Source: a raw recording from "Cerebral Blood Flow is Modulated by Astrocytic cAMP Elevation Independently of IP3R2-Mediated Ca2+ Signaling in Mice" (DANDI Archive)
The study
Astrocytes wrap the brain's blood vessels. The authors ask whether raising astrocyte cAMP changes vessel diameter, and whether this needs calcium release through the IP3 receptor type 2. bPAC, a bacterial enzyme that makes cAMP under blue light, is expressed in mouse cortical astrocytes by AAV.

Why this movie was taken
It is one of many recordings, made to follow astrocyte calcium around bPAC activation; control mice serve as comparison. It was not chosen for what it shows and may be uneventful. An awake 10-week-old female C57BL/6J mouse is filmed over somatosensory cortex with a one-photon macroscope. Left: fluorescence of a red astrocyte calcium indicator (brighter when calcium rises); vessels are dark, single cells are not resolved. Right: smoothed change from the first 14 s (mid-grey none, white brighter, black dimmer; ±40.9%). Blue light is on at 14.2-15.2 s; the even flash then is light leak. Excerpt of 0-89.4 s, 0.6 s per frame, each averaging three raw frames. Contrast is fixed; motion and bleaching are uncorrected. Blood volume, movement and bleaching also change brightness. Scale not recorded.

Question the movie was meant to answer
Does astrocyte calcium signal change after the blue-light pulse, and if so when, where and in which direction?

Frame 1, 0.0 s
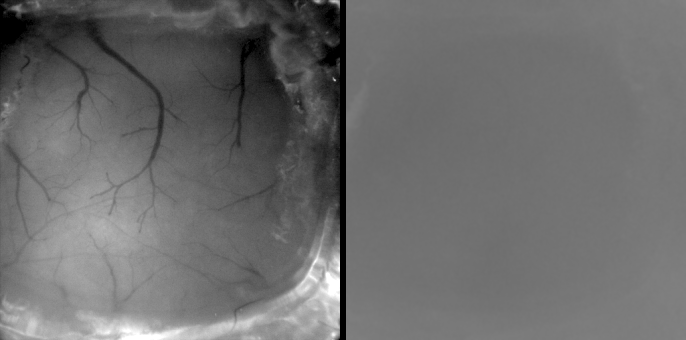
Astrocytes tile this patch of somatosensory cortex, and their endfeet sheathe the vessels that enter from the pial surface. Here the vessels stand out because blood absorbs light and carries no indicator: several thick trunks run in from the window's margin and split into finer branches, though form alone does not separate arteries from veins. The glow between them is pooled indicator signal from many astrocytes, strongest around the far branches of the large central trunk. That patch could mean denser expression or stronger illumination as easily as higher resting calcium. The bright rim is probably bone, cement or membrane at the window's edge.

In astrocytes generally, noradrenaline and other transmitters acting on Gq-coupled receptors drive IP3, which opens IP3R2 on the endoplasmic reticulum and releases calcium. cAMP is a separate messenger, and how far it feeds into calcium release is less settled: in olfactory bulb astrocytes, β-adrenoceptors raised cAMP without calcium (PMC13355343). This mouse carries bPAC in its astrocytes, so the blue pulse at 14.2 s should raise cAMP directly, bypassing receptors.

For now the tissue is at rest. The change map is almost uniform, about 5% below its zero over the cortex, so no regional calcium event stands out. That level is the quiet rest against which later changes are best judged. Because the mouse is awake, arousal could still produce spontaneous events before the light.

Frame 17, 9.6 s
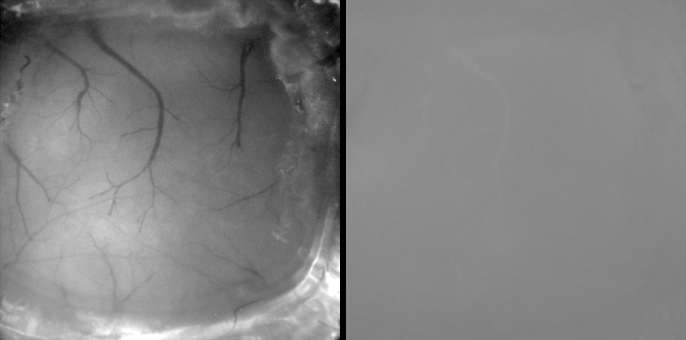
The astrocyte indicator signal stays level until 7.8 s, then rises from 8.4 s across the whole field by 9.6 s, more than four seconds before the blue light, so light-driven cAMP cannot be the cause. The cortex moves from about 5% below the map's zero to about 4% above it. In awake mice, arousal or movement releases noradrenaline, which can raise calcium in nearly all astrocytes of a field at once (PMC9352348). The brain also shifts very slightly as the rise begins, which would fit the mouse moving, though behaviour is not shown.

Calcium is not the only reading, though. The brightest bony rim gains only a point or two, which argues against light simply added over the field, but dimmer margins gain about two thirds as much as the cortex. The large central trunk stands out as a faint bright line although blood carries no indicator. Scattered light, the slight movement, or a small fall in blood absorption could contribute. No vessel clearly changes calibre.

The slight dimness at rest probably reflects a baseline average raised by this brightening. Responses after the pulse must now be judged against an unsteady baseline.

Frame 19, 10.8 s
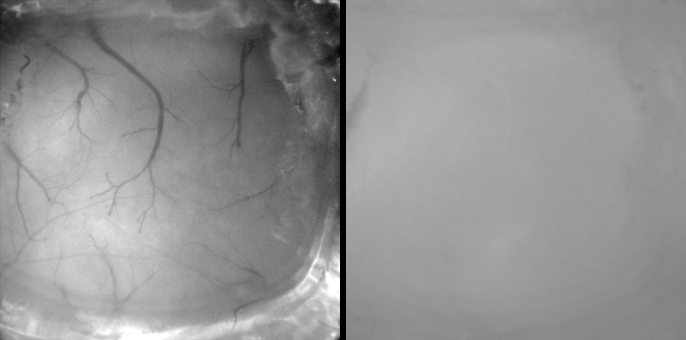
Astrocytes across the cortex are probably raising their calcium together, still more than three seconds before the blue light, so bPAC-made cAMP cannot be the cause. The indicator signal keeps climbing through 10.2 and 10.8 s, from about 4% to roughly 11% above baseline over much of the cortex. The cortex now brightens clearly more than the surrounding rim, and its outline emerges in the change map. Tissue at the window's edge lags, including a dark streak beside the brightest flank. That contrast favours a signal from the indicator-bearing tissue.

The rise is broad, a little stronger on one flank and in a small patch, with no travelling wavefront. This would suit a diffuse neuromodulator such as noradrenaline, released during arousal or movement. Slight brain shifts continue through the climb, as they would if the mouse were moving, though behaviour is not shown. The large trunk's bright trace fades as the parenchyma catches up, and no vessel clearly changes calibre. Blood-volume change or movement may still contribute.

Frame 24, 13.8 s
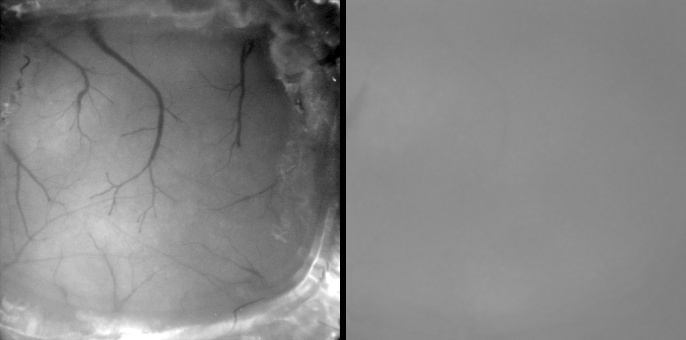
The astrocyte population is still recovering from a spontaneous event when the blue light is about to arrive. Its indicator signal peaks at about 11.4-12.0 s, strongest on the flank already ahead and roughly 18 points above the quiet level, then falls steadily by about three points a frame across the whole cortex. At 13.8 s it is about 4-5% above the map's zero, which means only half of the rise has been lost. If calcium drives this, release from stores has probably slackened while pumps clear the cytosol.

The vessels reverse their contrast: the central trunk, faintly bright at 10.8 s, becomes a dark line in the change map by 12.0 s, joined by other trunks through 12.6-13.2 s. They brighten less than the tissue between them, as expected if the rise comes from astrocytes and not from blood. Increased blood volume, which commonly follows arousal, could deepen these lines and hasten the decline, but calibre does not visibly change and movement could mimic it.

The pulse will therefore land on a falling, still elevated signal, so a further drop alone would not demonstrate a cAMP effect.

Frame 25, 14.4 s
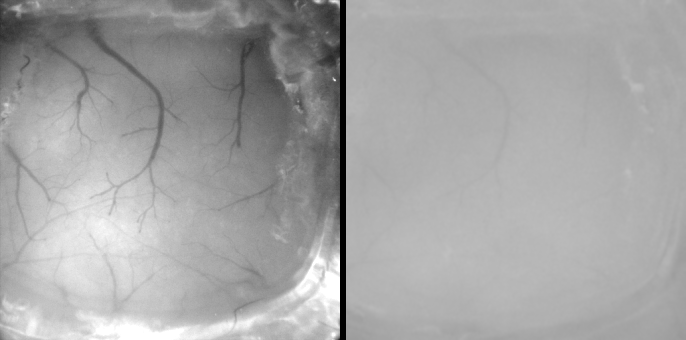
Blue light is now turning on bPAC in the lit astrocytes, and they should be beginning to make cAMP from ATP. The movie cannot show this step, because the sensor reports calcium.

The signal jumps in one frame from a few percent to roughly 15% above baseline, but that is the expected light leak and not a calcium response. The non-cortical rim, with its bony or cemented patches, brightens about as much as the astrocyte-bearing cortex. The earlier spontaneous rise instead built over several frames and came to favour the cortex. A control mouse without bPAC shows a similar one-frame jump.

The large trunks, hardly visible in the change map at 13.8 s, reappear as thin dark lines. Haemoglobin absorbs blue light strongly, so blood probably returns less of the added light; no vessel visibly changes calibre. Whatever the astrocytes' calcium is doing, including the decline already under way, is hidden for as long as the leak lasts.

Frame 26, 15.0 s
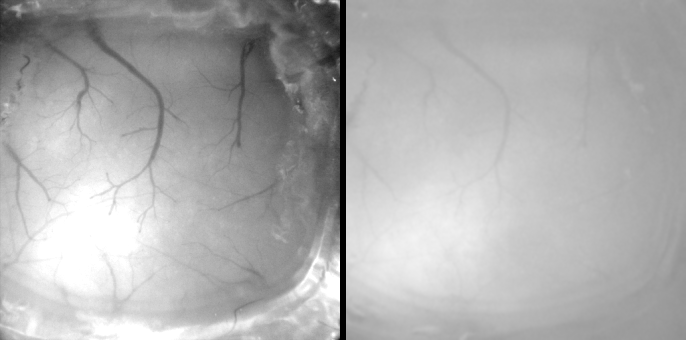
The astrocytes are probably already raising their calcium while the blue light is still on, although leak still covers part of the signal. The leak has weakened in this frame: the rim loses about a third of its added light. Yet the indicator signal over the cortex climbs, to roughly a third above baseline around the far branches of the central trunk, where resting signal was strongest, and to about 20% on the flank ahead in the spontaneous event and across the opposite one. A fading, even leak cannot do this. The vessels sharpen as dark lines because the tissue between them gained more, again pointing to the indicator-bearing parenchyma.

Less than a second after light onset is fast for bPAC to build cAMP and for cAMP to trigger calcium release. Blue light can also brighten some red calcium indicators directly, as R-GECO1 does (PMC3586699), and a beam centred on that patch would leave the same pattern. A control mouse given the same pulse makes that less likely here, since its cortex dimmed with the rim at this moment. Leak should vanish once the light is off; a calcium rise should outlast it.

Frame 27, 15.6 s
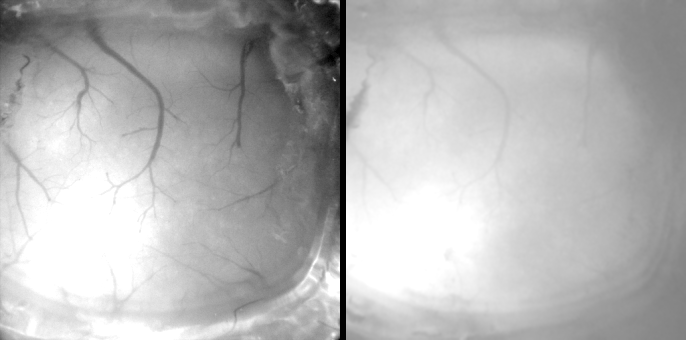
The astrocytes are most likely in a strong, widespread calcium rise that has outlasted the blue light, which went off at 15.2 s. The rim beyond the cortex has fallen back toward baseline as the leak ended, yet the indicator signal over the cortex climbs further, to roughly 25-30% above baseline on average and about 20% on the opposite flank, and passes the map's 40.9% ceiling around the far branches of the central trunk. This already exceeds the spontaneous event, and the cortical outline and dark edge streak seen then return.

Photoactivated indicator should be fading by now: in R-GECO1 it decays over about a second (PMC3586699). A control mouse given the same pulse is back at its pre-light level at this moment, which argues against both an indicator artefact and a startle response as the main cause. Nor does the brain visibly shift, as it did with the spontaneous rise. bPAC-made cAMP is therefore the likeliest trigger, probably by promoting release from stores through IP3 receptors, although the movie reports neither step. The bright patch may hold more bPAC or receive more blue light. Vessels brighten less than the tissue, with no visible change in calibre.

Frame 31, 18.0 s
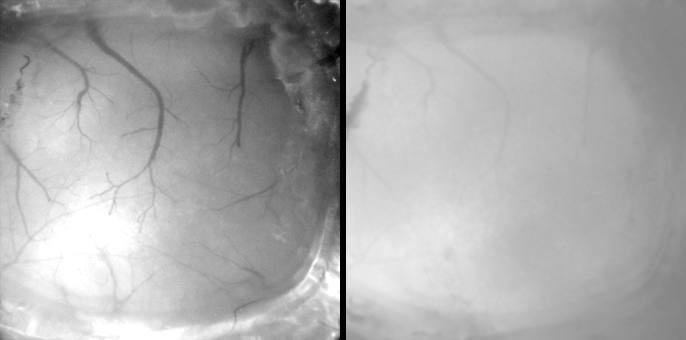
The astrocytes reach the peak of their calcium response about a second after the light goes off, then begin to recover. The indicator signal climbs once more at 16.2 s, when the region above the map's ceiling widens around the far branches of the central trunk. It then falls across the whole cortex, to roughly 20% above baseline at 18.0 s and about 30% in that patch. A rise continuing after light-off further weakens direct photoactivation as the main explanation.

The decline is broad, with no travelling wave, so cells probably slow store release together while pumps clear calcium. In frog oocytes bPAC shuts off in the dark with a time constant of about 10 s (PMC8522238), so cAMP need not have fallen. A brief startle-driven noradrenaline release would have a similar time course, but a control mouse given the same flash showed no such rise. Added blood volume could hasten the fading, but no vessel clearly changes calibre.

Because the map is fractional, denser indicator alone would not explain the strong patch; more bPAC, more blue light or less background could.

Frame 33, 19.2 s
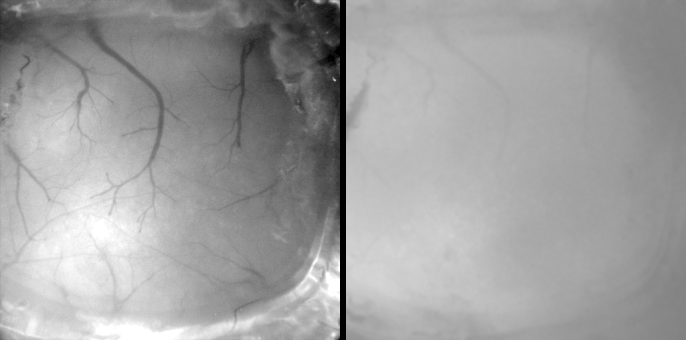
The astrocytes keep recovering together, and their calcium is probably being pumped back into stores and out of the cells faster than it is released. The indicator signal falls steadily through 18.6 and 19.2 s, to roughly 15% above baseline over much of the cortex and 23% around the far branches of the central trunk. That patch's lead narrows to a few points over the flank nearest it, and the opposite flank is lowest, so the pattern shrinks in place and does not spread.

Three seconds after the peak, the astrocytes keep nearly 60% of their rise above the quiet level before the light, whereas the spontaneous event had lost half of its rise in about two seconds. Release prolonged by lingering cAMP could explain this slower recovery, but so could a larger calcium load that takes longer to clear.

The vessels' dark lines fade in the change map as the parenchyma dims. Growing blood volume alone would more likely deepen them, which weakens it as the main cause of the decline, and calibre does not visibly change.

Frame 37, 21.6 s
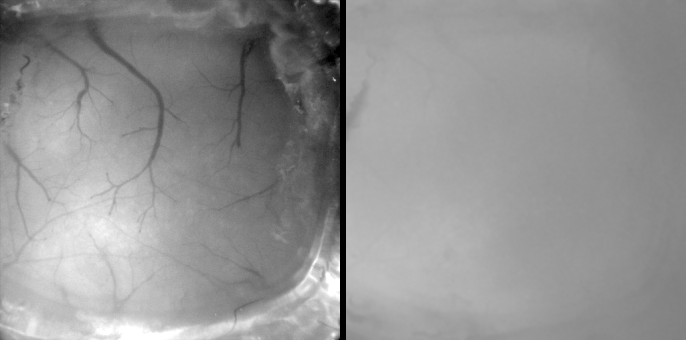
The astrocytes carry on clearing their calcium together, and by 6.4 seconds after light-off the response has lost more than half its peak. The indicator signal falls to roughly 10% above baseline over much of the cortex and about 15% around the far branches of the central trunk, which still leads only slightly. The decline looks somewhat slower than just after the peak, as expected if pumps work less hard as cytosolic calcium drops.

With bPAC closing over some 10 s in the dark in other cells (PMC8522238), cAMP may still be raised while calcium falls. Calcium would then not simply track cAMP: release may be limited by store depletion, IP3 receptor inactivation or fading IP3.

The vessels almost vanish from the change map as tissue and vessel changes converge, and none visibly changes calibre. No second rise or spread appears.

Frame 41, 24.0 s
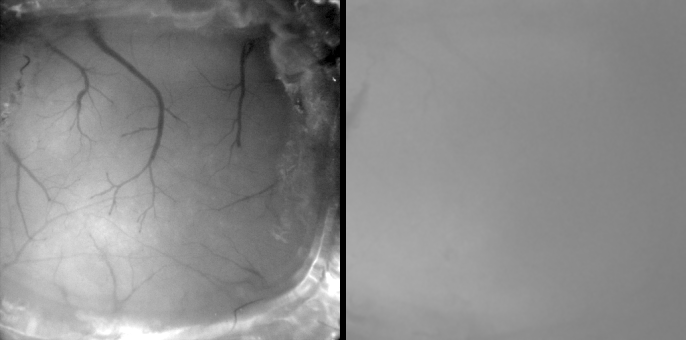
The astrocytes are still some way from resting calcium when their recovery nearly stalls. The indicator signal falls through 22.2 and 22.8 s, then barely changes to 24.0 s, settling at roughly 8-11% above baseline around the central trunk's far branches and on the neighbouring flank, and only about 3% on the opposite one. The baseline average includes the spontaneous event, so the true elevation above quiet rest is about five points larger. Roughly 30% of the peak therefore remains.

This residue, nearly nine seconds after light-off, keeps the map of the light response: strongest around the far branches, weakest on the opposite flank. Slow pumping at low calcium could leave such a tail, and weak continued release, perhaps helped by lingering cAMP, could hold it up. Renewed arousal could offset the decline, although this pattern differs from the first spontaneous event. The rim is close to its level before the light, so upward drift of the whole picture is unlikely.

Faint dark vessel lines persist near the proximal trunks, without visible change in calibre.

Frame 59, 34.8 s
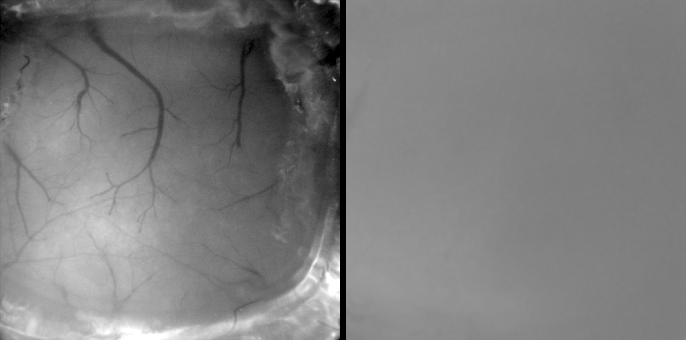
The astrocytes go through a further, much weaker calcium rise on top of a slowly falling residue. The indicator signal changes little to 25.8 s, climbs in two steps at 27.6 and 30.0 s to about 11% above baseline over much of the cortex, then falls through 31.2 and 33.0 s to within a few percent of baseline at 34.8 s.

The added rise is about five points, less than a third of the spontaneous event before the light, but it has the same breadth: it gains about equally in the flank, patch and opposite side, and the cortical outline and dark edge streak sharpen. A slight brain shift accompanies the second step. Another burst of arousal, with noradrenaline release, is therefore the simpler explanation. A delayed release helped by lingering cAMP is possible, and movement or blood volume may contribute.

The residue has not cleared by 34.8 s. The signal is still about six points above quiet rest before the light, ten around the central trunk's far branches and four on the opposite flank, while the rim is level, so a weak calcium elevation probably persists nearly 20 s after the pulse. No vessel visibly changes calibre.

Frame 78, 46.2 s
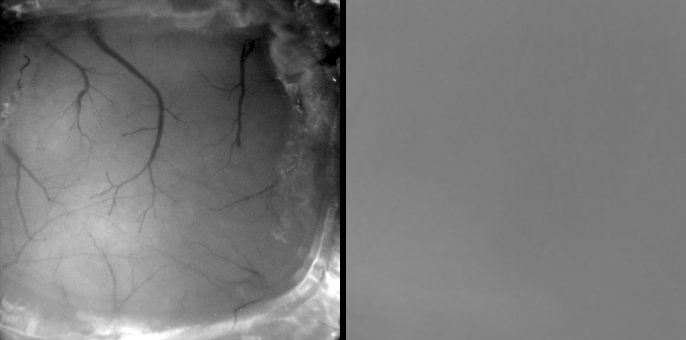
The astrocytes approach resting calcium slowly, with two small rises on the way. The indicator signal rises by about four points to 37.8 s, dips by 41.4 s, rises by nearly five points to 43.2 s, strongest on the flank that led the first spontaneous event, and is near the map's zero by 46.2 s. Each is about the size of the rise at 30.0 s and may be weak spontaneous calcium activity.

Between them, the lowest level keeps sinking. At 46.2 s the cortex is still about four points above its quiet level before the light, six to seven around the central trunk's far branches and two on the opposite flank, although the rim has dimmed slightly. The light response therefore seems to leave a fading tail at least 31 s long. Lingering cAMP or slow calcium clearance could hold it up, though cAMP itself remains unseen and less absorption by blood could add to the signal.

At 42.6-43.2 s the large central trunk appears as a bright line, as it did at 9.6 s, together with the tissue rise. Because blood carries no indicator, a slight fall in blood absorption, scattered light or brain movement probably contributes. No vessel visibly changes calibre.

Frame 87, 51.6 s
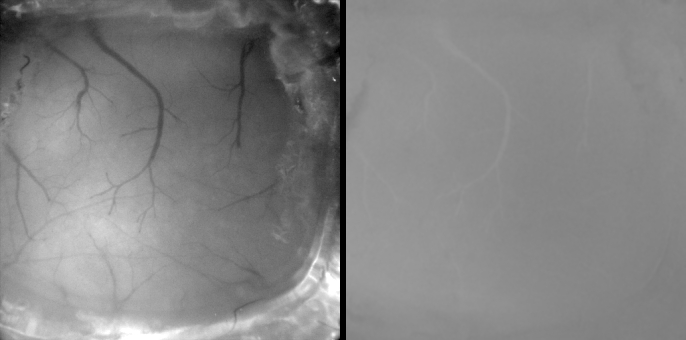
The astrocytes are probably entering another spontaneous calcium rise, more than half a minute after the blue light. Their indicator signal bottoms at 46.8 s, creeps up through 51.0 s, then climbs faster, to about 4% above baseline over much of the cortex and 6-7% on its leading flank at 51.6 s. The rise is broad, and the dark edge streak seen in earlier events returns. The brain shifts slightly from 50.4 s, as it did when the first spontaneous event began, so renewed arousal or movement with noradrenaline release remains the simplest driver, although behaviour is not shown.

The vessels change too: the central trunk turns faintly bright in the change map from 48.0 s, before most of the tissue rise and before the shift, and other trunks and branches join it by 51.6 s. Blood may be absorbing less light, for instance through slight constriction, which noradrenaline can cause. Light scattered from brightening tissue or endfoot calcium could also contribute, and the shift may add to the later brightening. The trunk's width stays the same to within a few percent, so constriction remains a guess.

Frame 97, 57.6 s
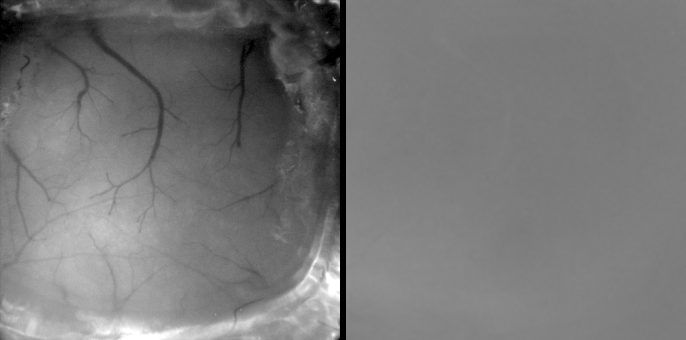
The astrocytes complete another brief, field-wide calcium rise, most likely a spontaneous one. Their indicator signal peaks near 52.8 s at about 7% above baseline, 9-10% on the flank that leads the spontaneous rises and around the central trunk's far branches, holds a shoulder to about 55 s, then falls faster to about the map's zero by 57.6 s, when the cortical outline and dark edge streak have gone. The whole field rises and falls nearly together, as expected if a diffuse signal such as noradrenaline drives release and then wanes while pumps clear calcium.

The rise is about nine points, half of the one before the light, so any lingering bPAC-made cAMP does not visibly strengthen it. At 57.6 s the cortex remains about four points above its quiet level before the light, so rest is not yet fully restored.

The trunks' bright lines fade just after the tissue peaks, return at 55.8-56.4 s as it dims, then almost vanish. Unlike at 12.0 s, they never clearly turn dark, so a large blood-volume increase is less likely here. Reduced blood absorption could explain the bright lines, as could movement or a focus shift; no vessel visibly changes calibre.

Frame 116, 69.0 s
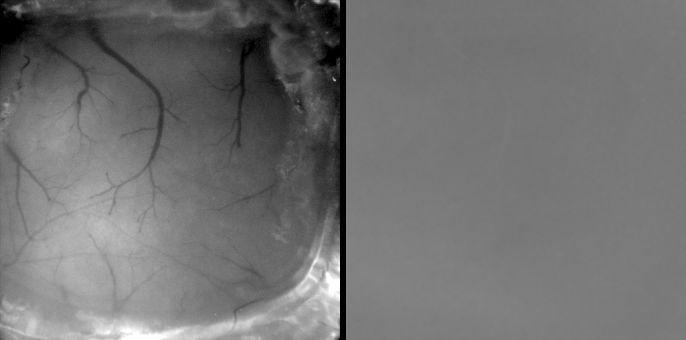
The astrocytes reach their quiet level from before the light for the first time since the pulse, then give one more brief rise. Their indicator signal slips to about 4% below the map's zero by 59.4-60.6 s and stays near there through 64.8 s. The first quiet frames lay at the same level, because the baseline average includes the pre-light event. The fading tail of the light response has therefore nearly gone some 45 s after the pulse, with at most two or three points left around the central trunk's far branches; slight bleaching could hide a little more.

The signal then climbs from 65.4 s to 2-3% above the map's zero across much of the cortex at 67.2 s, 4-5% on the leading flank and around the far branches, and falls back below zero by 69.0 s. This rise of about seven points is as large as most earlier ones after the light. A slight brain shift accompanies it, so a burst of arousal or movement is the likeliest driver.

The central trunk stays faintly bright in the change map from 59.4 to 67.2 s, long before the rise as well as during it, so vessel brightening does not by itself mark the start of a tissue rise. Lower blood absorption or a small shift remains possible; calibre does not visibly change.

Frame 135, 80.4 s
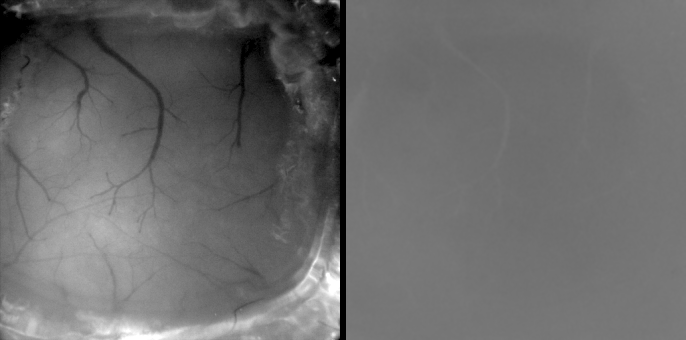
The astrocytes settle into quiet rest, probably with little calcium release, and show no new field-wide rise. Their indicator signal slips to roughly 6% below the map's zero by 72.6 s, least around the central trunk's far branches, then wanders by about a point through 80.4 s. The cortex is now outlined because it is slightly dimmer than the rim, as it was in the first quiet frames and the reverse of the calcium rises. A baseline lifted by the pre-light event explains most of this. The remaining dimming, one to two points below the first frames, is shared by the rim, so bleaching or drift is likelier than a real fall in resting calcium.

The central trunk and other large trunks dim nearly as much as the cortex, by slightly under one point less, so they stand out as faint, steady bright lines. Tissue light scattered over the vessels would make the two dim together, and slightly lower blood absorption than in the first frames could leave the small difference. No calibre change is visible, and nothing suggests a late calcium response to the light.

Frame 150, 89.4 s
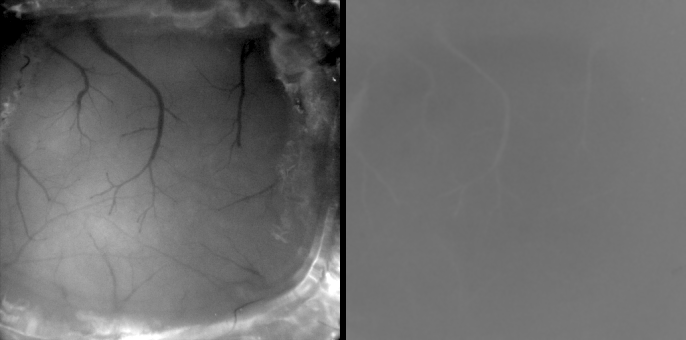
The astrocytes stay in quiet rest to the end, with no late calcium response: their indicator signal wanders between about 5% and 7% below the map's zero across the cortex, close to the quiet level before the light, and no clear field-wide rise develops.

The vessels change slightly. In the change map their lines stay faint to 86.4 s, then sharpen by 87.6-89.4 s along the central trunk, its far branches and neighbouring trees, while the tissue changes by only a point or two. Tissue dimming alone therefore does not explain these lines. Less blood in the vessels, perhaps from slight constriction, would let more light through, but a small brain shift could do the same, and calibre does not visibly change.

Overall, the astrocytes' largest rise followed the blue light, was brightest around the central trunk's far branches, peaked near 16.2 s, had lost about 70% by 24 s and left a weak tail to about 60 s. bPAC-made cAMP is its likeliest cause: other recordings of this mouse and two other bPAC mice show a similar rise, whereas a control mouse given the same pulse shows only leak. That is one control, so startle or a light effect on the indicator is unlikely but not excluded.

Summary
Astrocytes raise cytosolic calcium mainly by IP3-driven release from the endoplasmic reticulum, and pumps then clear it; in this mouse bPAC adds cAMP under blue light. Vessels appear dark because blood absorbs light and carries no indicator.

The astrocytes were already active before the pulse: their signal rose across the cortex from 8.4 s, peaked at 11.4-12.0 s and had lost only half of that rise when the blue light arrived. Light leak masked them at 14.4 s. As the leak weakened at 15.0 s their signal climbed, outlasted the light at 15.6 s and peaked near 16.2 s, about 30% above baseline over the cortex and above 40% around the central trunk's far branches. It fell to roughly 10-15% by 21.6 s and nearly stalled by 24.0 s, with about 30% of the rise above quiet rest left. A weak tail, still strongest around the same branches, faded to the quiet pre-light level by about 60 s. Smaller field-wide rises of four to nine points peaked near 30.0, 37.8, 43.2, 52.8 and 67.2 s, probably driven by arousal. From about 70 s the astrocytes stayed quiet. No vessel visibly changed calibre.

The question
Yes, the signal increases after the pulse. It is uneven by 15.0 s, clear of the leak at 15.6 s, maximal near 16.2 s, about 70% gone by 24.0 s and back at quiet rest by about 60 s. The whole cortex takes part, most strongly around the central trunk's far branches, with no travelling wave. There is no lasting decrease: the late level, below the map's zero, matches the quiet level before the first event apart from a point or two of bleaching or drift. Frames at 14.4, 15.6, 16.2, 24.0, 36.0, 46.8 and 60.6 s show this.

The movie answers timing, place and direction fairly clearly. The cause comes from comparison: two other recordings of this mouse and one from each of two other bPAC mice peak at about the same time, whereas a control mouse shows leak, no rise for several seconds, and spontaneous rises before and later. This favours bPAC-made cAMP over startle or indicator photoactivation. One control is few, true onset is hidden by leak, the baseline was unsteady, and the movie shows neither cAMP nor whether IP3R2 is needed.

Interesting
1. The light-linked rise and its tail were strongest around the central trunk's far branches, whereas the spontaneous rises mostly favoured one flank. In another recording of this mouse the early response led in the same place. Local bPAC or blue-light dose may shape the response. Fairly sure of the pattern, unsure of the cause: map expression and illumination, and move the beam.

2. A weak elevation outlasted the main response by more than half a minute, longer than bPAC's shut-off of about 10 s in oocytes (PMC8522238). Slowly cleared cAMP, continued store release or slow pumping could hold it up; lower blood absorption could add to it. Moderately sure, since the other bPAC recordings show tails of varying length and the control shows none: image a cAMP sensor together with calcium, and test IP3R2 knockouts.

3. The spontaneous rises were field-wide, and several came with a slight brain shift, absent at the pulse. They could report bursts of arousal and noradrenaline. Those after the light were four to nine points against eighteen before it, with no steady decline among them. Fairly sure of the events, unsure of the driver: record pupil, movement and a noradrenaline sensor, block α1-adrenoceptors, and film longer without light.

4. The vessels switched between darker and brighter than the tissue in the change map: dark at 12.6 s, bright at 51.6 s, and bright again at 89.4 s while tissue changed little. Blood volume may vary partly independently of astrocyte calcium. Low confidence, since movement or focus could mimic it: register the frames, add haemoglobin imaging, and measure diameters by two-photon microscopy.

